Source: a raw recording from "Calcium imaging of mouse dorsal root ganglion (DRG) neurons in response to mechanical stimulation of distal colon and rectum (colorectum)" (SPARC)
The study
Colorectum, spinal nerves and T12 to S1 DRGs were removed together and kept in 32–34°C Krebs solution. The authors stimulate the attached colorectum mechanically (distension, mucosal shear) and then chemically, to characterise the sensory neurons that serve it and map where they lie.

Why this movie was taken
It is one of many recordings made to survey ganglia for responding neurons; nobody chose it for what it shows. It is the T13 ganglion of mouse 20200625 (female, 25.1 weeks, saline group). VGLUT2 sensory neurons express GCaMP6f (brighter when calcium rises); widefield. The stimulus, read from the file name, is probably graded colorectal distension (steps from 15 to 60 mmHg); onset times are not recorded. Top panel: fluorescence as deposited, reduced in size. Bottom panel: same field, aligned, each spot's rise over its baseline relative to its surroundings (black none, white 19%), lightly smoothed; it hides field-wide changes, and focus shifts, movement or debris can light it up. 175 frames, one in 12 of 2100, so brief events can be missed. No time stamps (complete recordings of this series last about 30 to 35 s); scale not recorded. Only a small share of the neurons serve the colon.

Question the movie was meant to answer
Do any neurons in this ganglion change their calcium signal during the recording, and if so where, when and for how long?

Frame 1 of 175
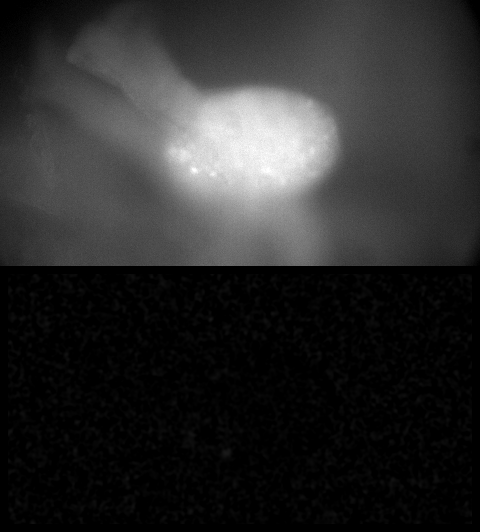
This is a T13 dorsal root ganglion, a capsule packed with sensory cell bodies whose single axon splits, one branch running to the periphery and the other to the spinal cord. The strands leaving one end, and the dimmer trunk at its lower side, are probably its roots and spinal nerve. When distension stretches colonic endings, spikes travel along the axon and invade the soma, where voltage-gated channels admit calcium. GCaMP6f then brightens quickly, and in earlier work on such ganglia returned to baseline within 1 to 2 s of a spike [PMC6513768], so sustained glow implies repeated spiking or slow calcium clearance. Colonic afferents are a minority here (about 3% of VGLUT2 neurons in lumbosacral ganglia [PMC6513768]), so graded distension should recruit few cells, if any.

At present the ganglion looks close to rest. Its even glow is pooled resting GCaMP6f from many out-of-focus VGLUT2 neurons, while a few compact somata stand out along the margin nearest the strands. Their brightness alone could mean high expression, elevated resting calcium or poor health, rather than firing. The change map is almost empty: only one faint spot at that margin, and a weaker patch beside it, sit just above background. These could be small calcium elevations already present or slight movement of bright cells; later frames must decide.

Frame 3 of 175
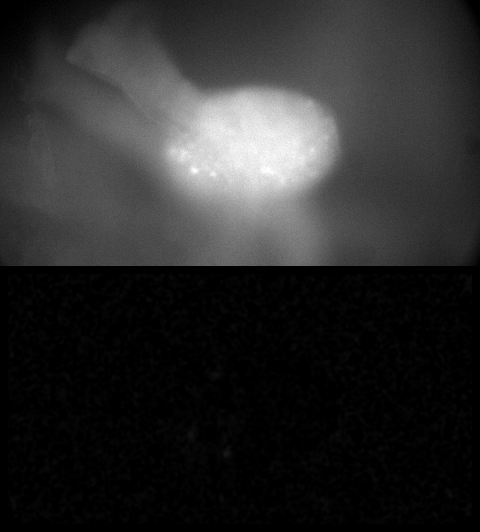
The ganglion stays near rest, with no neuron showing a clear calcium rise or fall. The faint spot at the margin and the weaker patch beside it persist in the same places, and another very weak spot sits near where the strands join, all only slightly above background. Their fixed positions make random noise less likely, but do not establish firing.

If this recording has the usual length, the interval is only about 0.4 s, too short to separate a GCaMP6f signal still decaying after earlier spikes from a steady, slightly raised calcium level. Slight focus differences, or local bleaching that makes early frames exceed the baseline, could also give such weak signals. The brightest somata keep their appearance, so their brightness still cannot be read as activity. No abrupt recruitment of cells is visible, consistent with either no effective stimulus yet or few colonic afferents here.

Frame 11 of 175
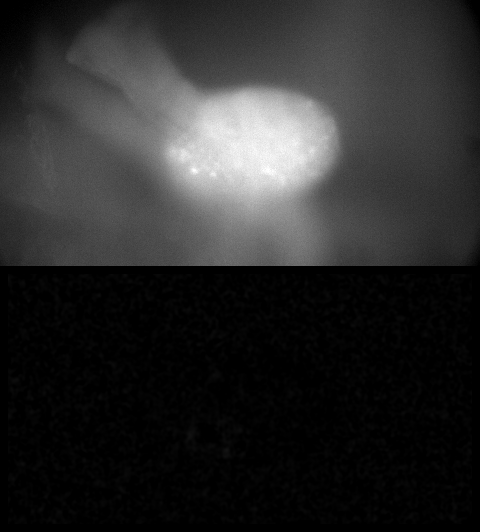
The ganglion remains near rest: no soma shows a rise that stands clear of the flicker between neighbouring frames, and no group of cells is recruited together. The two weak signals at the margin nearest the strands stay in place but waver, and the more compact one now looks slightly fainter and more diffuse.

At the usual recording length, about 1.5 s has passed. A GCaMP6f transient left over from a brief burst should mostly have faded by now, so that explanation loses ground for the part that persists. Slow calcium clearance or low ongoing firing remains possible. However, the signals are now ill-defined patches around an empty area rather than a distinct cell body, which probably favours a small focus or position change among the bright somata, or uneven bleaching. If distension has begun, it has not visibly driven any neuron in focus here; brief responses between sampled frames could still be missed.

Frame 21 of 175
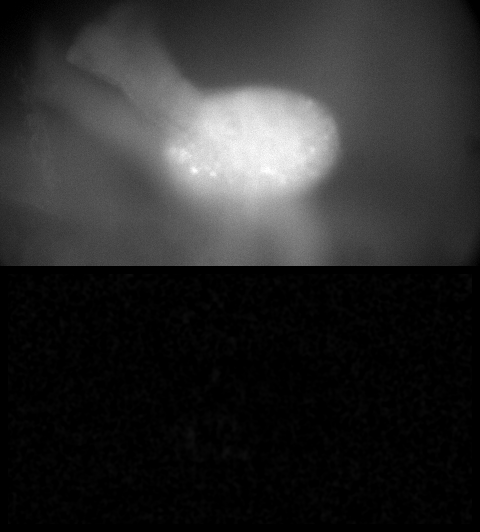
The ganglion stays near rest through this interval, and no neuron separates itself from the background with a calcium rise. The weak signals at the margin nearest the strands, and the fainter one near where the strands join, waver by no more than neighbouring frames differ. They end about as faint as before, or slightly fainter and more spread out, while the bright somata keep their positions and appearance.

At the usual recording length, almost 4 s have now passed. A neuron firing hard during distension should produce a compact, soma-sized GCaMP6f rise that climbs quickly, and nothing here does. Slow fading of these patches would fit uneven bleaching or a small focus drift, and a slowly clearing calcium load is possible but less likely given their ill-defined shape. The quiet could mean that distension has not begun, that pressure is still below threshold, or that few colonic afferents lie in this focal plane; the frames cannot separate these.

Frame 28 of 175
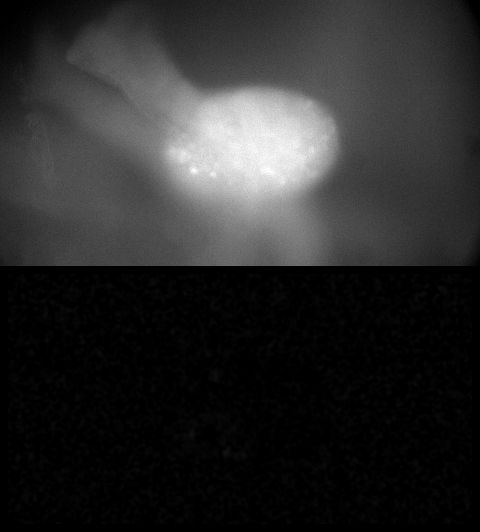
The ganglion shows no new calcium event in this interval, about 1.3 s at the usual recording length, and its neurons in focus stay near rest. The weak signals beside the bright marginal somata, and the one near where the strands join, flicker in place without building into a soma-sized GCaMP6f rise. The slight fading I suggested earlier has not clearly continued, so it was probably within the flicker and is poor evidence for either bleaching or slow calcium clearance.

Roughly 5 s in, no cell has stepped up and held a higher level, as a slowly adapting distension afferent would probably do during a maintained pressure step. Either no effective stimulus has arrived, or any colonic neurons here are below threshold, out of focus, or firing too sparsely to stand out from the ganglion's pooled glow. The bright somata also remain steady, which fits strong expression or stable resting calcium better than bursts of firing.

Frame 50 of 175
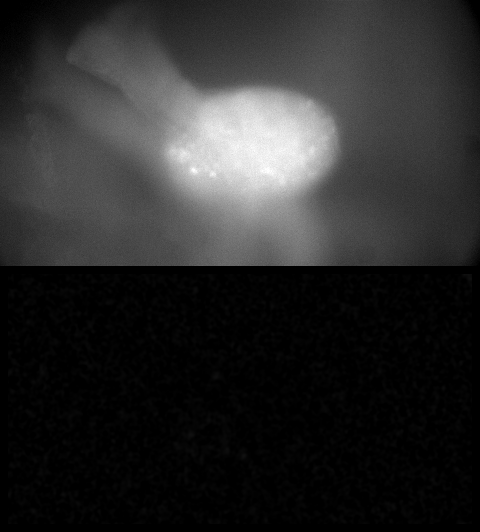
No neuron switches on and holds, but one cell near the bright marginal somata may have fired briefly. Over roughly the 4 s of this interval, at the usual recording length, its weak signal grows more compact from about frame 34, peaks near frame 40 at 2 to 3% above its later level, and has faded by about frame 50. It is soma-sized and stays in one place while the ganglion holds still, so a small calcium transient is now a better explanation than movement. In similar ganglia a single spike raised GCaMP6f by about 3% or more and the signal recovered within 1 to 2 s [PMC6513768], so one or a few spikes in a cell slightly out of focus would suffice.

A slight focus change is not excluded, since the spot near where the strands join dims over the same frames and partly returns. Isolated spikes could be spontaneous; colonic afferents also fire sparsely near threshold. Whether pressure has yet risen is unknown, and no sustained distension response is visible in the focal plane.

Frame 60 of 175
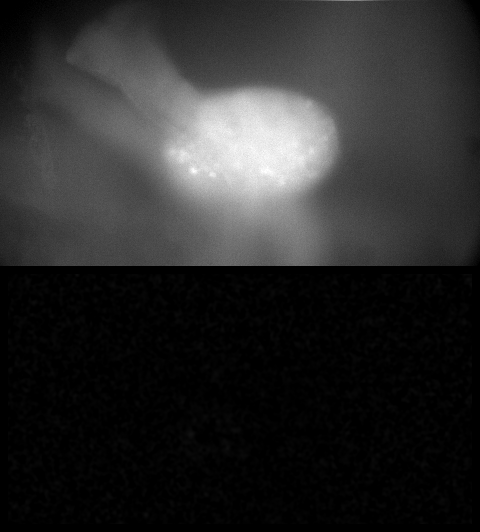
The ganglion's neurons in focus stay near rest for about another 2 s at the usual recording length, and none makes a convincing calcium response. The weak spot near where the strands join becomes slightly clearer around frames 53 to 58 and has largely faded by frame 60. A soma firing a few spikes could brighten GCaMP6f for about that long, but the spot lies at the ganglion's edge, with no distinct cell body there, and it has come and gone before. The ganglion also shifts toward its strands by less than a tenth of a soma's width between about frames 54 and 62, so a steep edge moving slightly is probably the better explanation.

The patch beside the bright marginal somata nearly vanishes at frame 55, then returns just as faintly, while the somata themselves hold their appearance. About 11 s in, no in-focus neuron has sustained a higher calcium level, and whether distension has begun remains unknown.

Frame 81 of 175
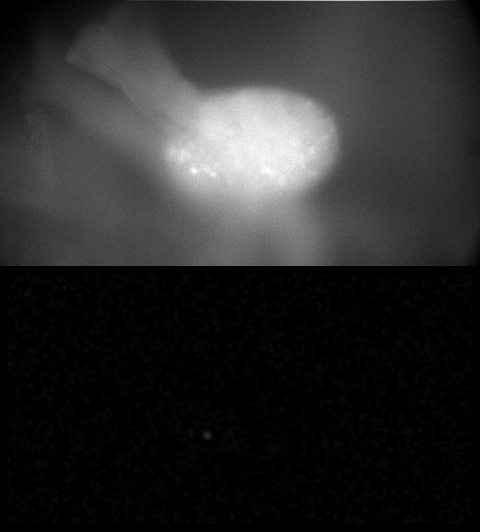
A single neuron at the margin nearest the strands now begins to raise its calcium, the first convincing response in this ganglion. A compact, soma-sized GCaMP6f signal stands between two of the bright somata, and a cell body there that barely showed before is becoming visible in the fluorescence itself. The rise leaves the noise at about frame 77 and has reached only about 3 to 4% by frame 81, some 0.7 s later at the usual recording length, with each frame higher than the last. Spikes invading the soma and opening voltage-gated calcium channels are the likeliest source, but this is still the foot of a rise, not a completed one.

The older weak patch beside it barely changes and its bright neighbours do not light up with it, which makes movement or focus shift a weaker explanation. The rise is probably diluted by out-of-focus glow. At about 15 s, this could be a colonic afferent crossing its pressure threshold, but spontaneous firing is equally possible without the stimulus time. Its size and duration are not yet known.

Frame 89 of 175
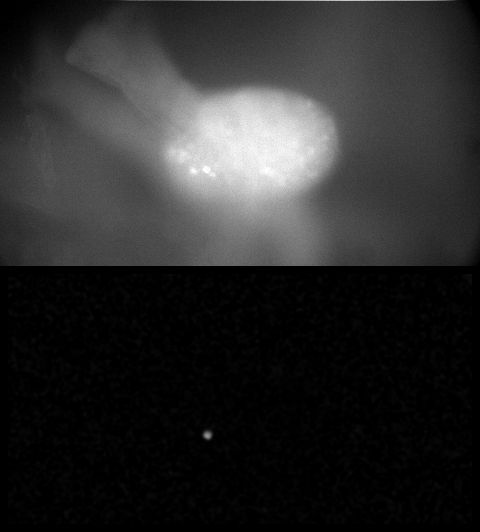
The same neuron keeps taking in calcium faster than it clears it. Its GCaMP6f signal climbs at every sampled frame over about 1.5 s at the usual recording length, from about 3% to roughly a tenth above baseline, and has not yet peaked. In the fluorescence, its soma now matches or outshines the bright cells on either side.

A short burst would normally have begun to fade by now. The neuron is probably still firing, with each spike adding calcium before the last load is cleared; release from internal stores could contribute. No separate steps ride on the climb. In similar ganglia single-spike transients could be told apart up to about 4 spikes per second and merged into a raised level by 8 [PMC6513768], so spikes alone would need to come faster than that, unless sparse sampling and smoothing hide them; a slow, spike-independent calcium rise is the alternative. The signal stays soma-sized while its neighbours remain steady, arguing strongly against a focus shift.

A gradual climb like this would suit a distension afferent driven by rising or held pressure, but ongoing spontaneous firing would look the same. No second neuron joins it.

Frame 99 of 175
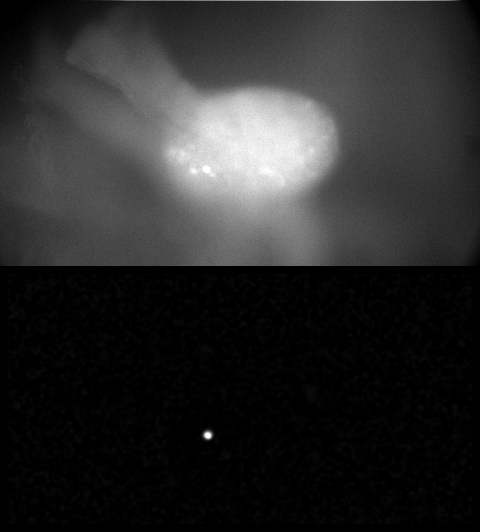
The same neuron is still accumulating calcium. Its GCaMP6f signal climbs from roughly a tenth above baseline to the map's 19% ceiling by about frame 95, some 1.1 s later at the usual recording length, and the soma is now the brightest cell on this margin. The unclipped rim goes on rising, but less steeply, which suggests the soma is a little over a fifth above baseline by frame 99. The steepest part of the climb has passed: entry still exceeds removal, but the gap is narrowing.

The whole climb has now lasted about 4 s, much longer than GCaMP6f takes to respond to one brief burst. Sustained firing is the likeliest cause, with calcium entering faster than pumps and mitochondria remove it. A slowly adapting distension afferent under rising or held pressure would do this, but spontaneous discharge or failing calcium control in an unhealthy cell would also fit.

Its bright neighbours stay steady, so the drive is not shared with them. Two faint signals of about a percent appear around frames 95 to 99: a soma-sized one at the place near the bright somata that brightened around frame 40, and a more diffuse one toward the opposite end of the ganglion. Both could be brief transients from weakly active cells, or small focus changes.

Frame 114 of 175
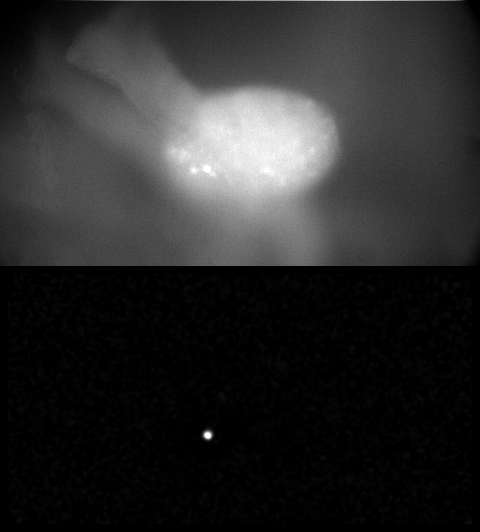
The same neuron is reaching a calcium plateau. Its centre stays at the top of the map's scale for the whole interval, about 2.8 s at the usual recording length, while the unclipped rim creeps up by about a tenth and levels off by about frame 110. Scaled from that rim, the soma probably peaks near 24% above baseline.

Calcium entry and removal are probably close to balance, which fits continued firing at a fairly steady rate. Without that supply, GCaMP6f should have faded visibly by now, unless clearance is unusually slow. The response has lasted about 7 s, as expected of a slowly adapting afferent under held pressure, but tonic spontaneous firing or failing calcium control remains possible.

The two faint signals seen near frame 97 are gone by about frame 105. Meanwhile a new faint spot appears deeper inside the ganglion, on the strand side of its centre: it is visible from about frame 104, is compact, and reaches about 2% near frame 109 before weakening by frame 114. A neuron below the focal plane beginning to fire is plausible, but no distinct soma is visible there, so it is not yet a second convincing response.

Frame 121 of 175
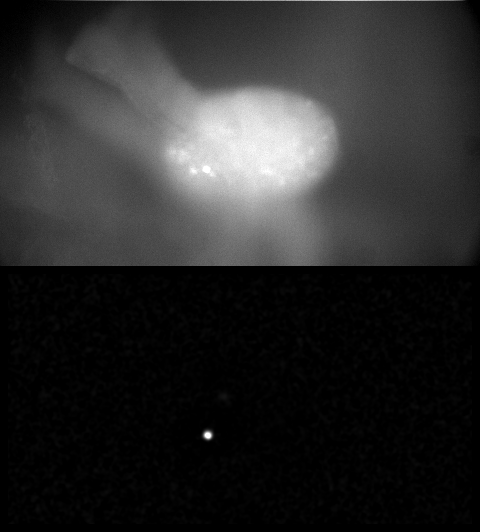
The same neuron keeps its calcium high for a further 1.3 s or so at the usual recording length, bringing its response to about 8 s. Its GCaMP6f signal stays clipped at the core and the rim slips by only a few percent of its height, so the peak has probably been reached and entry and removal are roughly balanced. Continued firing remains the likeliest supply, with unusually slow clearance the main alternative.

The possible second cell, deeper inside the ganglion on the strand side of its centre, brightens again. Its faint spot dips around frame 115, recurs in the same place from about frame 117 and by frame 121 is clearer than in its first rise. The brief dip coincides with a shift of the image by less than a tenth of a soma's width, so the signal may not have fallen at all. Its compact shape, steady position and renewed gain make a neuron below the focal plane, its rise diluted by overlying glow, more likely than a focus change. It is still only about two percent, with no distinct soma visible. Later frames must show whether it keeps climbing.

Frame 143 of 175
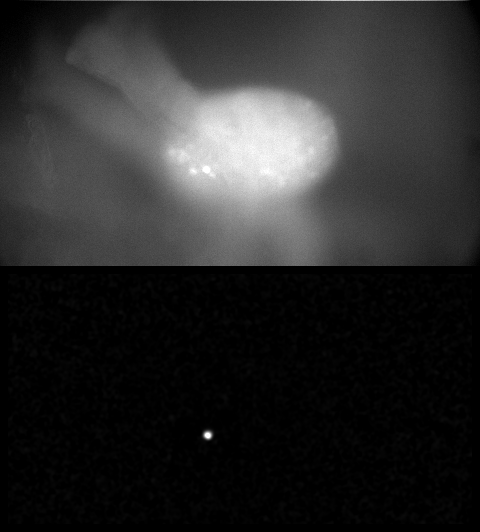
The same neuron holds its calcium high for about another 4 s at the usual recording length, so its response has now lasted roughly 12 s, but the level has begun to sag. The core of its GCaMP6f signal stays clipped, while the unclipped rim falls gradually, by about 7%, without the surrounding glow fading to match. Calcium removal is therefore slightly outpacing entry, as it would if firing slowly adapts; some bleaching of this bright cell could contribute. Continued firing still best explains so slow a decline. It shows no step that would tie it to graded distension: related recordings from this preparation used pressure steps of 5 s [PMC6513768], and if those were used here the response has outlasted two of them smoothly. Tonic spontaneous discharge or poor calcium clearance still fits.

The possible second cell peaks around frame 126, at about 2.5% in the centre of its spot, then fades slowly, with well under half its rise left by frame 143. Its compact shape and orderly rise and fall suit a deeper neuron that fired for a few seconds, but with no visible soma a slight focus change is not excluded. Only one neuron has responded convincingly.

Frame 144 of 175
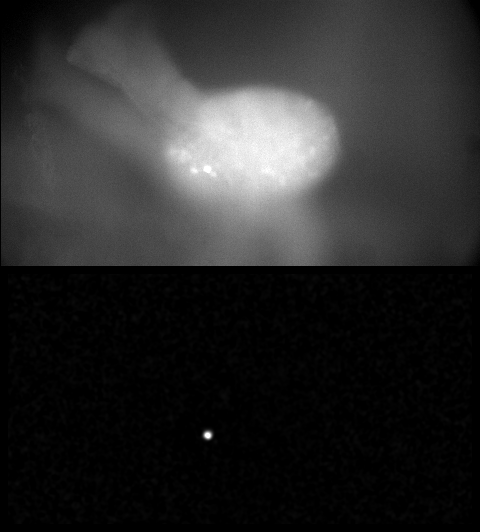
The same neuron still holds its calcium high, and no other cell has joined it in this single step, about 0.2 s at the usual recording length. Its clipped core and rim of GCaMP6f signal are unchanged, as expected if continued firing still supplies calcium about as fast as it is removed. So short a step cannot separate that from slow clearance.

The ganglion, its strands and its bright somata appear displaced together by about an eighth of a soma's width, away from the strands. This is a shift of the recorded image, not of the tissue: a blank strip opens along one edge of the field. It therefore says nothing about colonic contraction or a tug on the nerves. After alignment the neuron's signal stays the same and its bright neighbours stay dark in the change map, so sideways displacement cannot explain its response.

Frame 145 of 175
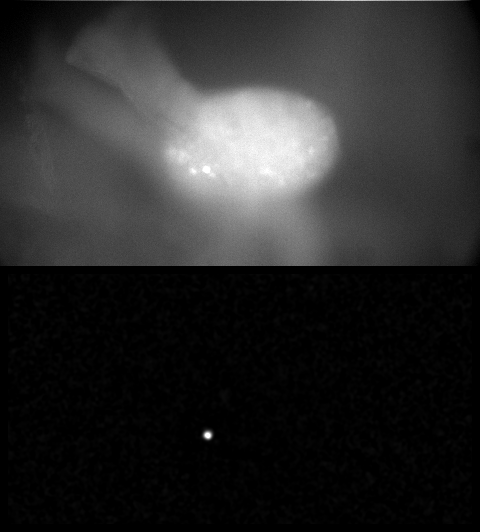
The same neuron still holds its calcium high, and its GCaMP6f core and rim are unchanged over this step of about 0.2 s at the usual recording length. Continued firing with entry nearly matching removal remains the likeliest cause, though so short an interval cannot exclude slow clearance. No other neuron begins to respond: the possible deeper cell leaves only a faint remnant, with no soma visible.

The ganglion is back where it lay before the displacement one frame earlier, and neither its edges nor its somata are sharper or more blurred than before. The tissue has therefore neither tilted nor moved in depth, and there is no sign of the colon pulling on its nerves. The responding neuron's signal is the same before, during and after the displacement, as its own calcium should be.

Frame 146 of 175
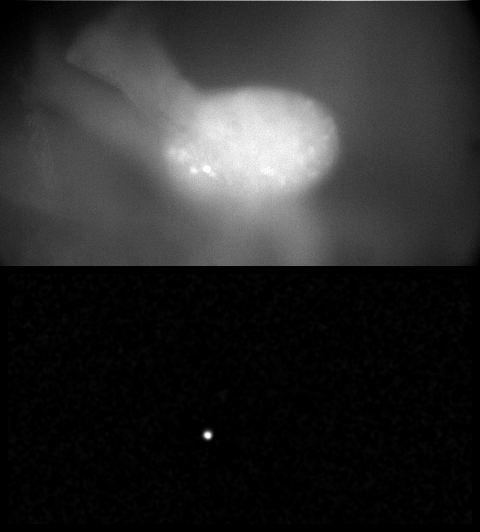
The same neuron keeps its calcium high through another step of about 0.2 s at the usual recording length, with its GCaMP6f core and rim unchanged and no other cell joining it. Continued firing that nearly balances calcium removal remains the likeliest cause, with slow clearance the main alternative.

The ganglion is displaced away from its strands by less than a tenth of a soma's width, and its sharpness does not change, so nothing shows it moving in depth. A shift of the same small size has already come and gone between about frames 114 and 121, with no lasting effect on the neuron's signal. It could be a slight movement of the preparation or of the recorded image; a colonic contraction is not shown. The responding neuron's steadiness through it again fits a real calcium elevation.

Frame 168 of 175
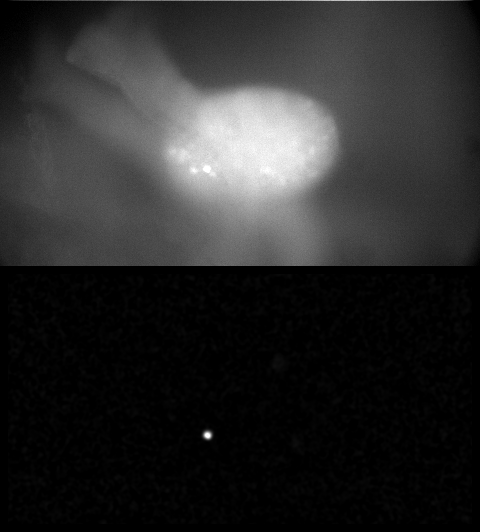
The same neuron keeps its calcium high for roughly another 4 s at the usual recording length, so its response has now lasted about 17 s. Its GCaMP6f core is still clipped, but the unclipped rim sags by a further 5% or so. The decline began before the small displacement and continues at much the same pace. Slowly adapting firing, with removal slightly ahead of entry, remains the likeliest cause; slow clearance or failing calcium control could also give so gradual a fall.

Two weak new signals appear. One, near the ganglion's margin on the side away from this neuron, grows from about frame 155 to about a percent by frame 166 and then holds. It is broader than a soma. A deeper neuron blurred by overlying tissue could do this; the ganglion's edge there is no sharper than before, so a focus change has no direct support, though it is not excluded. The other, toward the far end, leaves the flicker at about frame 165 and gains steadily through frame 168. It is more compact, but still only about a percent. Only one neuron has responded convincingly.

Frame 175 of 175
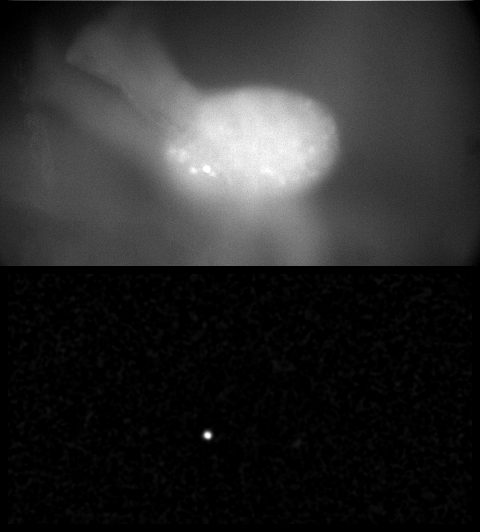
The same neuron still holds its calcium high when the recording ends, about 1.3 s later at the usual recording length, so its response has lasted at least 18 s and its end is not seen. Its GCaMP6f core stays clipped, but its rim is now about 18% below its height near frame 114, a slow sag rather than a flat plateau or a recovery. Firing that slowly adapts while calcium removal catches up remains the likeliest cause. Without a full recovery or stimulus times, a slowly adapting colonic afferent cannot be separated from tonic spontaneous firing or poor calcium clearance.

The weak signal near the opposite margin stops growing and becomes ragged by frame 175, when the background flicker also rises. The spot toward the far end instead keeps climbing, to nearly 2% at the end, and is compact and about the size of a soma. It is probably a second neuron beginning to respond, but the recording ends before that can be confirmed. This ganglion therefore shows one convincing responder and a late candidate, consistent with sparse colonic innervation but not proof of it.

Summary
Sensory neurons in this T13 ganglion send axons to peripheral targets, including, for a minority, the colon. Spikes invading the soma open voltage-gated calcium channels, and GCaMP6f brightens until pumps and mitochondria remove the calcium. Times assume the usual recording length. For about 14 s (frames 1 to 76) no neuron in focus held a raised level, though a soma-sized spot near the bright marginal somata rose by 2 to 3% around frame 40 and faded within about 2 s. One neuron at the margin nearest the strands then raised its calcium, from about frame 77, to 3% by frame 81 (about 15 s), roughly a tenth above baseline at frame 89 and the map's 19% ceiling by frame 95 (about 17.5 s). It levelled off around frames 110 to 114, probably near 24%, then sagged by about a fifth of its rise by frame 175 (about 32 s). Sustained, slowly adapting firing is the likeliest cause. The jump at frame 144 was a shift of the recorded image, not of the tissue, and left the signal unchanged; its bright neighbours stayed steady.

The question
Yes: one neuron, at the margin nearest the strands and between two steadily bright somata, changes its calcium convincingly. The onset is at about frame 77, the steep climb runs to about frame 95, the peak is near frames 110 to 114, and the signal is still high at frame 175: at least 18 s, with a slow decline but no recovery seen. The movie answers where and when clearly within the focal plane, but how long only partly, because the recording ends first. Weaker candidates of about 1 to 3% are a soma-sized spot beside the bright somata (around frames 34 to 50, fainter near 97), a deeper one inside the ganglion (about frames 104 to 150, in two rises), a diffuse one at the opposite margin (from about 155), and a compact one toward the far end that is still climbing at the end (from about 165). Sparsely firing or deep neurons are plausible, but focus changes are not excluded, and other recordings of this series also contain weak spots. Without stimulus times, nothing shows that distension caused any of these. Brief, deep or field-wide events could be missed.

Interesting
1. The neuron climbed smoothly for several seconds, peaked and then sagged slowly. In related recordings distension came in 5 s pressure steps, and single-spike signals recovered within 1 to 2 s and could be told apart up to about 4 spikes per second [PMC6513768]. This response shows neither pressure-like steps nor separable spikes, so it is either fast firing that outlasts single steps or a slow calcium rise not driven by colonic pressure. I am fairly sure of its shape, unsure of its cause; sparse sampling could hide spikes. Full-rate, unclipped traces aligned to pressure, with soma electrophysiology, would test this.

2. The responder was barely visible at rest, while its persistently bright neighbours never visibly responded. Bright somata may have high expression or raised resting calcium rather than activity. The contrast is clear, the explanation a guess. High-potassium challenge, calcium-independent reporter labelling and viability staining would help.

3. The large response stayed private to one soma for 18 s. Neuron-to-neuron coupling was found in 12.1% of sensory neurons after colonic inflammation but 0.7% in controls [PMC4602093], so its absence around one cell in a saline animal is expected. I am moderately confident, since small neighbour signals could be lost in out-of-focus glow. Confocal imaging while driving one soma, in inflamed and control ganglia, with and without gap-junction blockers, would test it.

